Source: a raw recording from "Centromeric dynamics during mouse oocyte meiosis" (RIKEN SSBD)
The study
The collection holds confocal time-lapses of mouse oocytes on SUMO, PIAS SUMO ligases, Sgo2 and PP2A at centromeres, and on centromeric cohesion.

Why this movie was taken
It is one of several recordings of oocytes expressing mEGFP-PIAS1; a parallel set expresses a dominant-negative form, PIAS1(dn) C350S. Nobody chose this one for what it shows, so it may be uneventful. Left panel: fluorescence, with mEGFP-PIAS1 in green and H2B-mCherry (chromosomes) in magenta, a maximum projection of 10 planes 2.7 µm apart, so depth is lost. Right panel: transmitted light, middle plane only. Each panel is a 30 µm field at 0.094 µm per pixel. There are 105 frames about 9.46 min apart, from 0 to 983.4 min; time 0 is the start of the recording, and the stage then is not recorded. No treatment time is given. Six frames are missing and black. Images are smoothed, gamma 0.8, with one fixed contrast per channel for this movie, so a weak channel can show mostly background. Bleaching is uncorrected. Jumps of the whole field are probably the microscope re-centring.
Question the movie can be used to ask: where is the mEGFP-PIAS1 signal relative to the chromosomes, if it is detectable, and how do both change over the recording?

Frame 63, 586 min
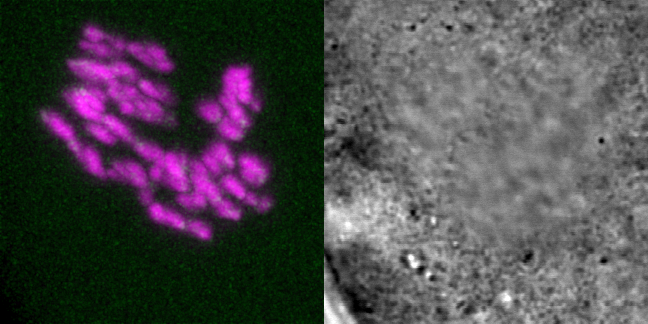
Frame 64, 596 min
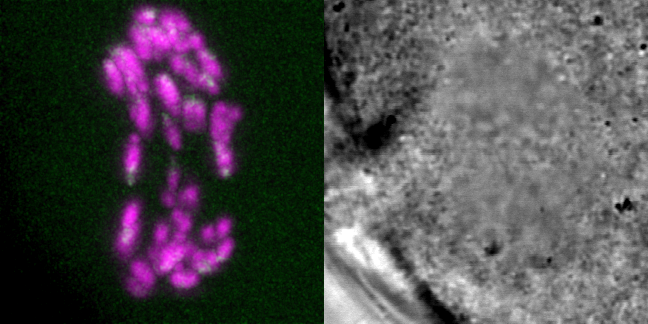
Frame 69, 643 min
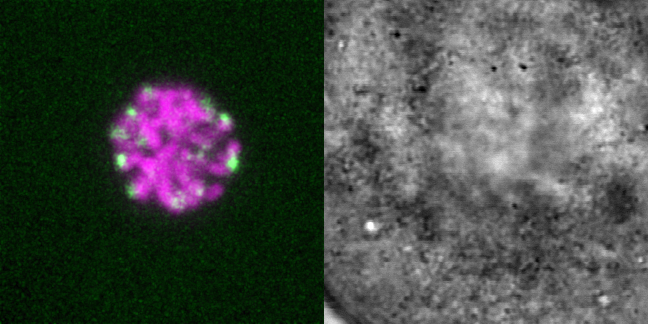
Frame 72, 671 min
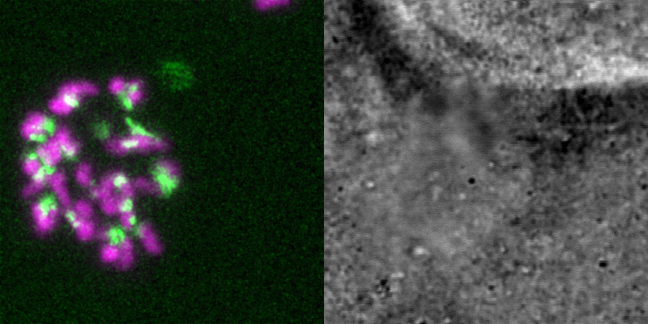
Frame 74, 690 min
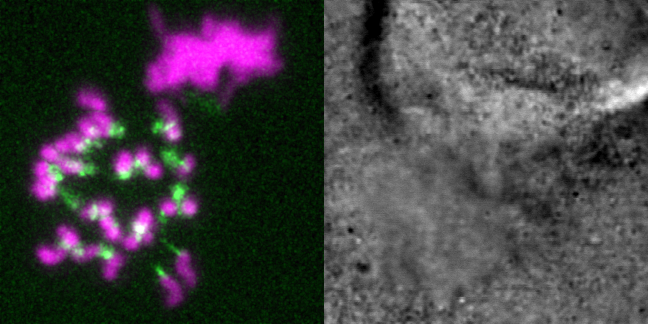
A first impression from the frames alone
PIAS1 focal recruitment switches on at anaphase I and peaks between the divisions, although unaligned meiosis I bivalents had no foci. Frames: bivalents carry no mEGFP-PIAS1 foci through hours of unaligned prometaphase I, only a weak even coat late on. Flecks appear at 586 min, mark both sets by 596 min, sharpen by 643 min and are brightest at 671-690 min, often where two dyad lobes meet. Being unaligned is therefore not enough for recruitment, since unaligned dyads are bright and unaligned bivalents are not. Knowledge: after arm cohesin is cut, telocentric sisters stay joined near their centromeres. Inference: an anaphase I event, such as a CDK1 dip, separase activity or exposure of inner pericentromeric sites, may license PIAS1 there. The diffuse PIAS1 level is also higher late than early, so protein supply is a confound, but the change over one or two frames is faster than its slow rise.

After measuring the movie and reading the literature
PIAS1 gathers near centromeres once anaphase I begins
In all three dividing mouse eggs examined, the tagged SUMO enzyme PIAS1 gathered into bright chromosome spots within about twenty minutes of the first separation, and in one egg that never divided it did not; the group behind these recordings appears to have published this already.

The tests that would name the trigger were not possible here: nothing blocked anaphase, CDK1 or separase, and no centromere marker or endogenous PIAS1 was imaged. What follows shows when PIAS1 gathers, not why.

PIAS1 attaches SUMO to other proteins. In the main oocyte it leaves the chromosomes when the nucleus breaks down, builds up in the cytoplasm for about ten hours, and lies as a weak even coat on the bivalents. Spot contrast is 1.16 in the last frame before separation, 2.25 when homologues part, 4.16 one frame later and about 11 between the divisions, while cytoplasmic PIAS1 grows 14% over the first two frames. Both sets carry spots. Later spots sit where dyad lobes meet, as expected for telocentric pericentromeres; that site is inferred.

Spots follow anaphase in 3 of 3 wild-type oocytes that divide, at about 444, 577 and 586 minutes, so clock time is not the trigger. The one wild-type oocyte that never divides (1 of 1) has no spots although its PIAS1 keeps rising; every readable frame was checked, and artificial spots of twice the cytoplasmic level would have been detected. One ligase-dead oocyte passes anaphase without spots (1 of 1), again where artificial spots would have shown. A second ligase-dead oocyte has none but never divides.

Several measurements go against a simple switch. H2B contrast also steps up when homologues part, in L13 by about the same factor as PIAS1, so projected chromosome geometry may contribute to the first frame. Two frames on, PIAS1 has clearly parted from H2B in L8 and L13. L16 rises slowly. Early ligase-dead frames are too noisy to exclude weak spots. L13 keeps spots to the end, so a peak confined between the divisions is not general. Polar-body chromatin reads low at two frames and high at one, probably merged with a dyad. Maximum projection, smoothing and per-movie contrast could not make separate spots on separate dyads that extend past H2B, but they prevent comparison of absolute levels between oocytes.

The finding is very probably the published point of the dataset. Ding et al. 2018 describe a post-anaphase SUMO pathway maintaining centromeric cohesion in mouse oocytes. The nearest paper opened, PMC12436617, cites it for PIAS being required after anaphase I. From memory only, its abstract reports SUMO2/3 and PIAS near centromeres in late anaphase I and telophase I. It could not be opened, so whether it plots this time course is unknown. The observation is sound, the anaphase link is well supported in few cells, and novelty is low.

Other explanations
1. Protein supply crossing a threshold: about 0.07. Cytoplasm changes 14% over L8 frames 62-64, and L10 (1 of 1) has no foci at a rising level. Against dismissal: contrast is set per movie, so absolute levels cannot be compared between oocytes, and chromatin coat also rises slowly before anaphase.
2. Projection overlap, bleed-through or compaction: under 0.05 for the main foci, but a possible part of the first-frame step (red rises too in L8 and L13). Later red stays 0.5-1.0 in L8 while green reaches 4.7. At L8 frames 74-75 foci are not H2B peaks; at L8 frames 64 and 73, and in L13, foci do lie on brighter than average H2B (182 against 138 at L8 frame 64). The dn movies have bright H2B without coat or foci.
3. Aggregates of overexpressed protein: about 0.05. They appear on both sets together and track anaphase.
4. Later brightening depends on unaligned or untensioned dyads: open. L8 and L16 fall as dyads align, but L13 does not stay low.

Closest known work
Nearest paper opened: PMC12436617 (passages). Same: it cites Ding 2018 for PIAS/SUMO being required after anaphase I in oocytes. Different: no PIAS1 imaging in the passages read. What is left as possibly new: the frame-level onset, the undivided oocyte L10 and the ligase-dead comparison, any of which Ding 2018 may already contain.
- Ding et al. 2018: no PMC copy found, not opened. Very probably these recordings.
- PMC8206635 (passages): SUMO2/3 at centromeric regions at MI and MII in mouse oocytes, citing Feitosa 2018. Concerns SUMO, not PIAS1.
- PMC11496499 (passages): SUMO-2/3 and Aurora B in mouse oocytes by stage; PIAS1 not described in the passages returned.
- PMC8013787 (passages), PMC7617652, PMC11876576 and PMC8629431: opened, cohesin protection; nothing on PIAS1 found.
- PMC6679583 (abstract only): SUMO in C. elegans oocyte anaphase; other site and species.

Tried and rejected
- A fixed-threshold spot count was unusable in L10, dn26 and GV frames, where it counts noise (L10 up to about 100 'foci', dn26 up to 15 or more). Replaced by contrast against cytoplasm, with ring noise and added artificial foci as checks.
- Early low-signal frames (L10 frames 20-29 at 2.99, early dn at 2.2-2.8) read as high as real onset foci but match ring noise, so they were not interpreted.
- Clock time as trigger: rejected by L13 and L8 at the same time point.
- Signal loss at metaphase II in L8: not measurable, field moves.
- A chromosome-free PIAS1-positive body appears between the two sets (L8 71-75, L13 53-56, L16 66-67), 3 of 3 dividing oocytes. Possibly a midbody or spindle remnant; outside this finding, not pursued. It also raises ring noise in those frames.

